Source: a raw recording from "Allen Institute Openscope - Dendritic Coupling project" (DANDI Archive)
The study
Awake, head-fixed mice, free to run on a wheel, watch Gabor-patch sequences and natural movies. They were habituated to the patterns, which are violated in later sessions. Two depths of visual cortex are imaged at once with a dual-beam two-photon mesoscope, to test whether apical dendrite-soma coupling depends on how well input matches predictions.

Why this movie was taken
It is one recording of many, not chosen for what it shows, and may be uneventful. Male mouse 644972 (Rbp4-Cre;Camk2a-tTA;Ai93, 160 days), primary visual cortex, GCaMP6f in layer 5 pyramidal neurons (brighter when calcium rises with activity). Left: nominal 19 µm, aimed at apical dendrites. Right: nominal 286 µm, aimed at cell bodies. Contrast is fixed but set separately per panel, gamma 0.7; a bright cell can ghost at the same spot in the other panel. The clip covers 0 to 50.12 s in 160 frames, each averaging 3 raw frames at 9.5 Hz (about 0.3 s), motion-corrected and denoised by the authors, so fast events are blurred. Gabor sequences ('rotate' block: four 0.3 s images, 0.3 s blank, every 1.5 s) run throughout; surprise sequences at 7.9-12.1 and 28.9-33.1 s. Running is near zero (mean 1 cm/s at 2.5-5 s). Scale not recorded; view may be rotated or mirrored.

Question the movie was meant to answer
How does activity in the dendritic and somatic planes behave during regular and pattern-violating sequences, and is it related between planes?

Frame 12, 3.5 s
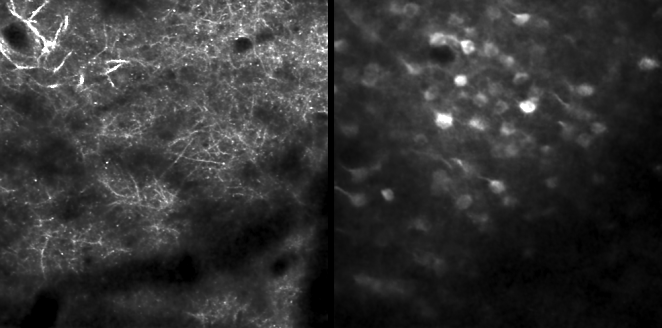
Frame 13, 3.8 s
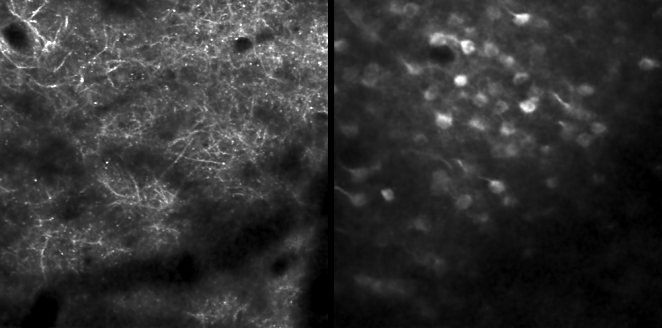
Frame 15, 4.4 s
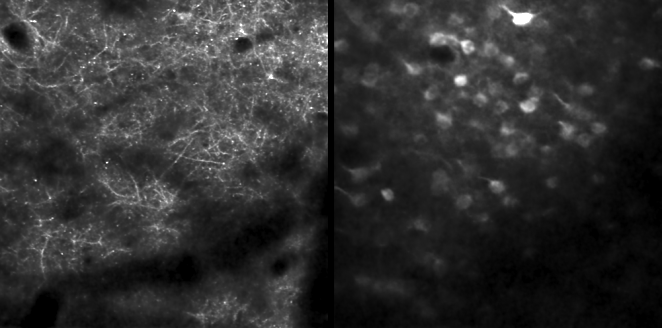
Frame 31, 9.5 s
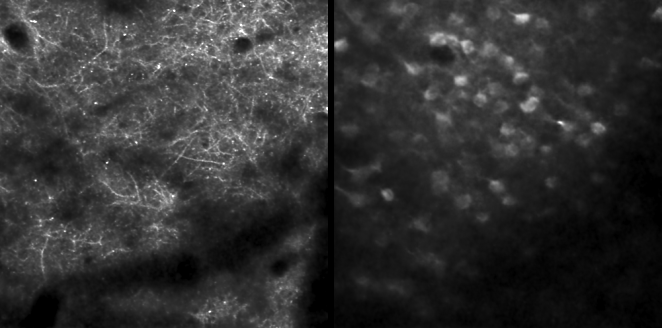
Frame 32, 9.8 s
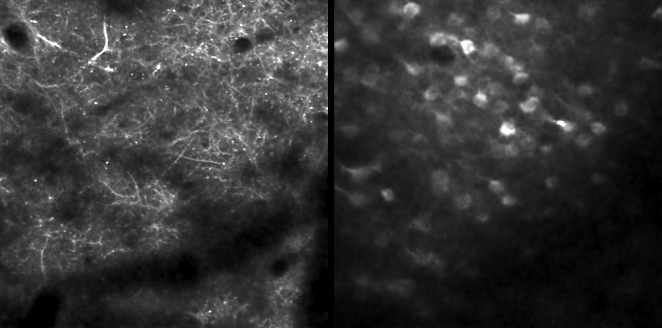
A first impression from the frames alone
Candidate somata are displaced from their co-active dendrites in broadly the same direction, as oblique apical trunks would produce. In the frames, the best-timed soma in each of these events lies on the same diagonal side of its dendrites, by a substantial part of the field. The notes used distance as an argument against pairing, assuming near-vertical trunks. If the optical axis is tilted relative to the cortical columns, a shared offset is expected. It also makes a prediction: tufts far along that diagonal (such as the branch at 17.0 s or the node at 4.4 and 8.5 s) would have parents in the dim vessel-shadowed region or outside the field, explaining flares without a soma. Caveat: most large dendritic events cluster in one corner, which biases the direction, and the displacements differ in length.

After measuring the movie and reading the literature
Dendrites and their cell bodies sit diagonally offset
In one mouse's visual cortex, dendrites near the surface tend to flare together with cell bodies lying about a third of the field away down and to the right; the recording in question only hints at this, but two other recordings of the same field show it clearly, as if the neurons lean relative to the microscope axis.

The decisive test, tracing trunks from tuft to soma, cannot be run here, and the main movie alone does not settle the claim: only 3 of 11 testable dendrite clusters pick a soma at the offset measured in the other sessions (p=0.09), none of 4 outside the busy corner.

Layer 5 pyramidal neurons send a trunk towards the surface, where it opens into a tuft. If the trunk runs along the microscope axis, an active tuft should lie over its soma. The first reader suggested that here co-active somata sit diagonally away. I correlated the planes at every lateral offset.

Two structures appear. A sharp zero-offset peak in every movie is the expected ghosting and a positive control. Separately, a broad peak lies down and right. After removing ghosts and grouping pixels into dendrites and somata, the main movie peaks at (+60,+110) px at zero lag, above all 72 time shifts. But rotated soma maps score as high, and without the top-left corner the pixel peak goes. Of the five named events, three have a best-correlated soma in that direction; 35.6 s has a better match elsewhere and 9.8 s is ambiguous.

Two other sessions of the same field carry the case. Five days earlier and one day later, peaks lie at (+90,+80) and (+60,+80), beating shifted, rotated and mirrored controls. At the held-out offset 7 of 14 testable clusters match in each (chance under 1), including 5 of 10 and 6 of 11 outside the corner. The pixel-map test was weaker in these sessions. Of three other mice, one has a similar peak, one a non-significant horizontal one, and one was not tested at this level.

Anatomy agrees in part. Tissue beside active somata is brighter up-left than opposite in 22 of 30, 20 of 31 and 17 of 28 somata across the three sessions, individually significant only in the first, day 161; the two mice without the offset show no such bias. Other polarity tests mostly failed.

I favour a columnar axis oblique to the optical axis, about 75%. Seen: offset, timing, recurrence in one mouse. Untested: trunk continuity, single-neuron identity, tilt cause. Neighbours in one tilted column, or a constant misalignment of the planes, remain possible. The 27 degree tilt assumes an unrecorded scale. The prediction about parentless flares failed to hold across sessions.

Soma-tuft coupling is known from traced neurons (PMC6974354). The record does not report an offset. Tilt is ordinary geometry, but here pairing by vertical overlap could pair wrong cells and favour ghosts.

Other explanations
1. Corner bias plus population co-activation. For: sufficient for the main movie alone. Against: outside the corner 5 of 10 and 6 of 11 clusters hit a held-out offset on days 155 and 161, which beat rotated and mirrored maps (1.14 vs 0.74; 1.11 vs 0.73). As the whole explanation about 8%.
2. Lateral misalignment of the two scan planes with vertical trunks. For: gives a fixed offset; same-spot ghosts do not exclude it. Against: about 135 um would be large; up-left brightness beside somata favours real tilt, but only partly. No fiducial could test it. About 12%.
3. Crosstalk. For: strong zero-offset peak in every movie. Against: it is sharp, at zero, and was masked. About 1%.
4. Neither of these, for example shared input arranged obliquely: about 4%.
Not exclusive: co-activity of neighbouring cells in one tilted column rather than one neuron. It implies the same tilt, and several nearby somata share credit for one cluster. It cannot be separated in dense labelling; about 35% that it contributes substantially.

Could processing create it? Each panel is one optical plane, not a depth projection, trimmed and shrunk alike. Averaging 3 frames limits timing to about 0.3 s, so co-activity of different cells can look synchronous, but would not by itself fix a direction. The denoising method is not described in the record text seen; an offset effect across separate files seems unlikely (inference). The planes keep their relative alignment across days within 2 px (shifts (5,-12) and (5,-12); (4,5) and (3,7), given as y,x), so a constant error in the planes' alignment remains possible. Each clip is about 50 s of over an hour.

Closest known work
Nearest: PMC6974354 (Francioni et al. 2019; opened, passages). Mouse V1 layer 5, GCaMP6, two planes on average 170 um apart, soma, trunk and tuft highly correlated, neurons followed along the trunk and reconstructed from z-stacks. Same: soma-tuft co-activity in this cell type and area. Differs: sparse labelling and traced identity; passages read give no population offset and do not infer trunk axis from activity. Left as new: recovering a soma-to-tuft offset from activity alone in densely labelled dual-plane movies.
PMC10192216 (opened, passages) and PMC10860604 (opened, passages): same group and Gabor stimulus, compartments not recorded together; the former notes that the window slightly compresses the brain.
PMC13537764 (opened, passages) and PMC7001879 (opened, passages): tufts and somata elsewhere in cortex; no offset found in the passages.
Searches on slanted trunks, window tilt and matching by correlation: nothing closer by title or opening.

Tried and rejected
- Pixel offset map with long time-shift nulls only: confounded with slow co-activation; replaced by short-jitter nulls, ghost masking and corner removal. A check returned no output; checks stopped on script errors.
- Corner-removed pixel maps: lost in main, not significant in day 155 (p 0.136, peak elsewhere), near-significant in day 161 (p 0.091 at (52,84)). The all-pixel day-161 map is itself p 0.068. ROI tests were then used, and held-out counts.
- Soma shuffling treats somata as exchangeable, so time-shift and geometric nulls were added.
- Brightest-process direction as independent proof: mostly non-significant; two-sided brightness count run instead, partial support.
- Parentless-flare prediction: mixed; not claimed.
- Vessels as tilt markers: seen by eye, correspondence unproven; not used.
- ROI test in rec_15984302: not run (noisier, differently processed).

